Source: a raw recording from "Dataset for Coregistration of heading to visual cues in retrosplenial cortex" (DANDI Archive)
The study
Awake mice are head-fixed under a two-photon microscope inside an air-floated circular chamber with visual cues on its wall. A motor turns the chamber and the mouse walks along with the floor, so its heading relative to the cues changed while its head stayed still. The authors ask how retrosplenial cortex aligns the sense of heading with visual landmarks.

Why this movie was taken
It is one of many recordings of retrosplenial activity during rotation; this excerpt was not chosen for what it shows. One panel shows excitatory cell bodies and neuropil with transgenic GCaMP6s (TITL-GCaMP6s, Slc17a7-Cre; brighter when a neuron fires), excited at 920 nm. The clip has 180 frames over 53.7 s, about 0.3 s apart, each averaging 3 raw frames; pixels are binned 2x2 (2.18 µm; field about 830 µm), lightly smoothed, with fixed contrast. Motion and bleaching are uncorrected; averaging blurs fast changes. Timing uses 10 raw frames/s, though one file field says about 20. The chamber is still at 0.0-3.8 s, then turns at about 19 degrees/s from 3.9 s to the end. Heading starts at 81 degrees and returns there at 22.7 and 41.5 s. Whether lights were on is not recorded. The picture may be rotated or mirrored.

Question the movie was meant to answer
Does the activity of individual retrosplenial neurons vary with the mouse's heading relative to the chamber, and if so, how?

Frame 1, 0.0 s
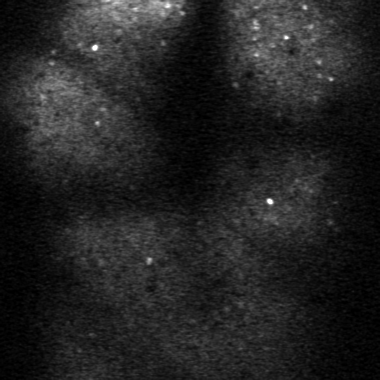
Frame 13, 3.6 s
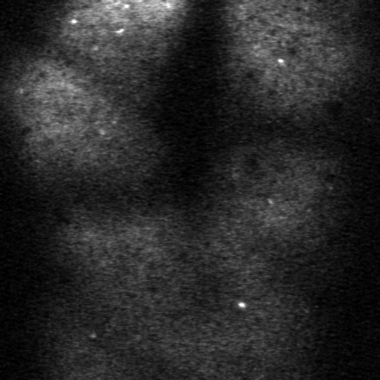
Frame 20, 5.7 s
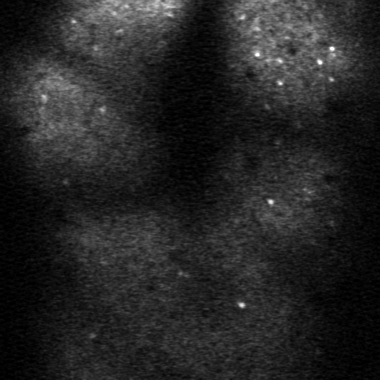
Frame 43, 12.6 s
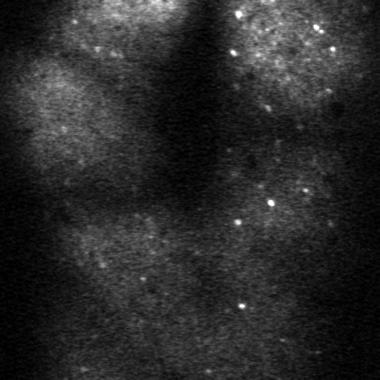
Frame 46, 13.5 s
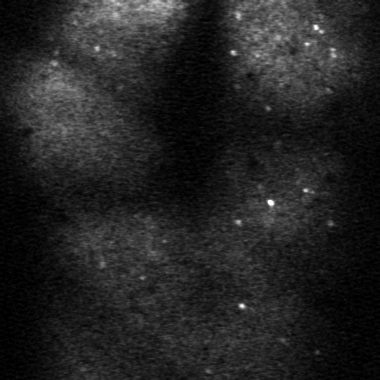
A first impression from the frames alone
The post-movement ensemble is already on at 0.0 s, while the chamber is still. Seen: the bright cells at 0.0 s sit at the positions of the set that dominates after later brain movements (about 27.0-27.9, 34.8-36.6 and 44.4-45.0 s). They include the strong cell below the dark band, the lower-left neuron with its small tail, a left-patch cell also bright at 34.8-35.7 s, an upper-left cell bright at 34.2-36.6 s, and two upper-right cells seen again at 27.0 s. They fade over 1.5-3 s, as they do after the later events. Inference: the movie opens in the falling phase of the same sequence, so an event probably ended a few seconds earlier. If so, the sequence needs neither rotation nor a change of heading. The notes treated this fading as an isolated burst. Cells were matched by eye, and the depth at 0.0 s is unknown.

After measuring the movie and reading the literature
Opening glow is a recurring cell group fading
Of 26 cells fading when the clip opens, 16 light up again after at least two of three later brain jolts, but the chamber had probably stopped turning only about a second earlier, so this does not show that the group fires without rotation.

What could not be tested comes first. The trigger of the opening glow lies before the excerpt: no earlier frames, body video or lighting record are available. The pattern test the first reader proposed is only borderline (r 0.55 against 0.20 +/- 0.22, p=0.06; residual p=0.29).

What is seen is narrower but solid in this one movie. Twenty-six retrosplenial cells fade during the still epoch. Sixteen of them light up after at least two of the three later events, against 43 of 343 other cells. No amplitude-matched draw in 5000 does as well, the circular-shift test gives p=0.006, and seven selection thresholds agree (p 0.006-0.012). Five of the 26 join no event. Sets that fade at other times are also often positive (median 0.41; 15% of 132 match the opening), mainly those drawn from post-event periods.

It is not optical. Inactive-tissue texture shows the opening plane equals resting and post-event planes (0.76-0.82), not the displaced plane (0.53-0.54), and the group fades while the brain holds one position. Averaging three raw frames cannot create a fade of seconds. Nor is it heading: the group is off on two of two returns to 81 degrees. Across ten later surges it is on after four of five with a large vertical excursion, failing at 12.6 s, and after one of five without, the turning onset. It is thus loosely tied to movement rather than strictly post-movement.

The inference that the sequence needs neither rotation nor heading change is not supported by any still epoch. Methods give 5 s rest after each 90-120 s of rotation, and turning onsets fall on a 125 s cycle, so the chamber had probably stopped about 1.1 s before frame 1. With decay near 2.2 s, firing in late rotation or at the stop can account for the glow. That a stop or postural adjustment triggered it is my inference, at even odds. Against it, three other movies open quiet, and motorised treadmill stops lower cortical activity in PMC10120783.

Repetition is poor: none of five movies repeats it clearly. In 5543, same mouse, 39 fading cells return after one of five displacements; 5597 was untestable.

The passages read of the source paper do not treat it. The nearest known result opened is recurrence of cortical ensembles (PMC8376248). What remains new is one field's example in retrosplenial cortex, and a practical warning: these still epochs begin about a second after a stop, so they are not rest baselines.

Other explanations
1. A displacement-and-surge event ended before frame 1, unrelated to the stop. For: set follows 4/5 surges with an excursion of at least 1.8 px and only 1/5 without; opening dx equals that at 35.4 s (-1.0 px); dim field with bright cells. Against: no earlier frames; the event would still fall within late rotation or about 1 s of rest. About 35%; not exclusive of a stop trigger.
2. Strong, easily driven cells seen by chance. For: plain pattern p=0.06, residual p=0.29; sets falling at other times often reach positive values (median 0.41, 15% at least 0.87, mostly from post-event times). Against: amplitude-matched draws 0/5000, p=0.006-0.012 at seven thresholds. About 12%.
3. Heading-tuned cells at 81 degrees. Against: off on 2 of 2 returns. About 3%, a lights-on-only response not excluded.
4. Depth, registration or projection artefact. Against: texture and position-matched frames. About 5%. Displaced frames do show another plane, so the set's silence there is not evidence about firing.
5. After-response to the view at the stop, or a light switch during rest. Lighting not recorded. About 10%.

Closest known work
Nearest opened: PMC8376248 (passages): the same coactive neuron groups recur in spontaneous and evoked activity, two-photon, GCaMP6s mice. Same: a recurring cell group. Differs: visual cortex, no rotation or brain displacement. What is left as new is only that a retrosplenial group recurs after brain displacement and in one opening of a rest period.
PMC10120783 (passages): widefield, motorised versus spontaneous locomotion. Same: widespread activation at motorised starts, like the partial recruitment at turning onset. Differs: regional averages; motorised stopping and post-stop show DECREASES, which goes against a stop-driven burst.
PMC7438634 (one passage): retrosplenial neurons with stable locomotion modulation; no burst or stop response in the passage.
PMC7318612 (passages): axial brain movement during running alters fluorescence; artefact rival.
PMC5557927 (opened): passages found did not bear on rest.
PMC8823706 (not opened; abstract): angular-head-velocity coding, a lead only.

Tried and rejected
- Plain pattern correlation as evidence: borderline, not relied on.
- Same-heading explanation: rejected, 2 of 2 returns off.
- Focal-plane and position explanation: rejected, though position correlates with the set (R2 0.36).
- Threshold choice as cause: rejected over seven cut-offs.
- Single-cell decay fits unstable, and set-mean fits for later events (1.4, 6.7, 10 s, the last at its bound) not comparable; so "fade as they do after later events" is not established quantitatively.
- "Post-movement only": rejected, the set also rises at turning onset; and it fails after the 12.6 s excursion.
- Replication: weak partial in 5543 only. A check returned nothing and was rerun; a check failed and was replaced by a check.
- Could the processing make it? Averaging 3 raw frames (0.3 s) blurs rises but cannot make cells fade for 2-3 s; single-plane imaging is covered by the texture test; excerpting at 3709 does hide the trigger, which is the main limit.
- Eight literature searches gave no cell-level match.

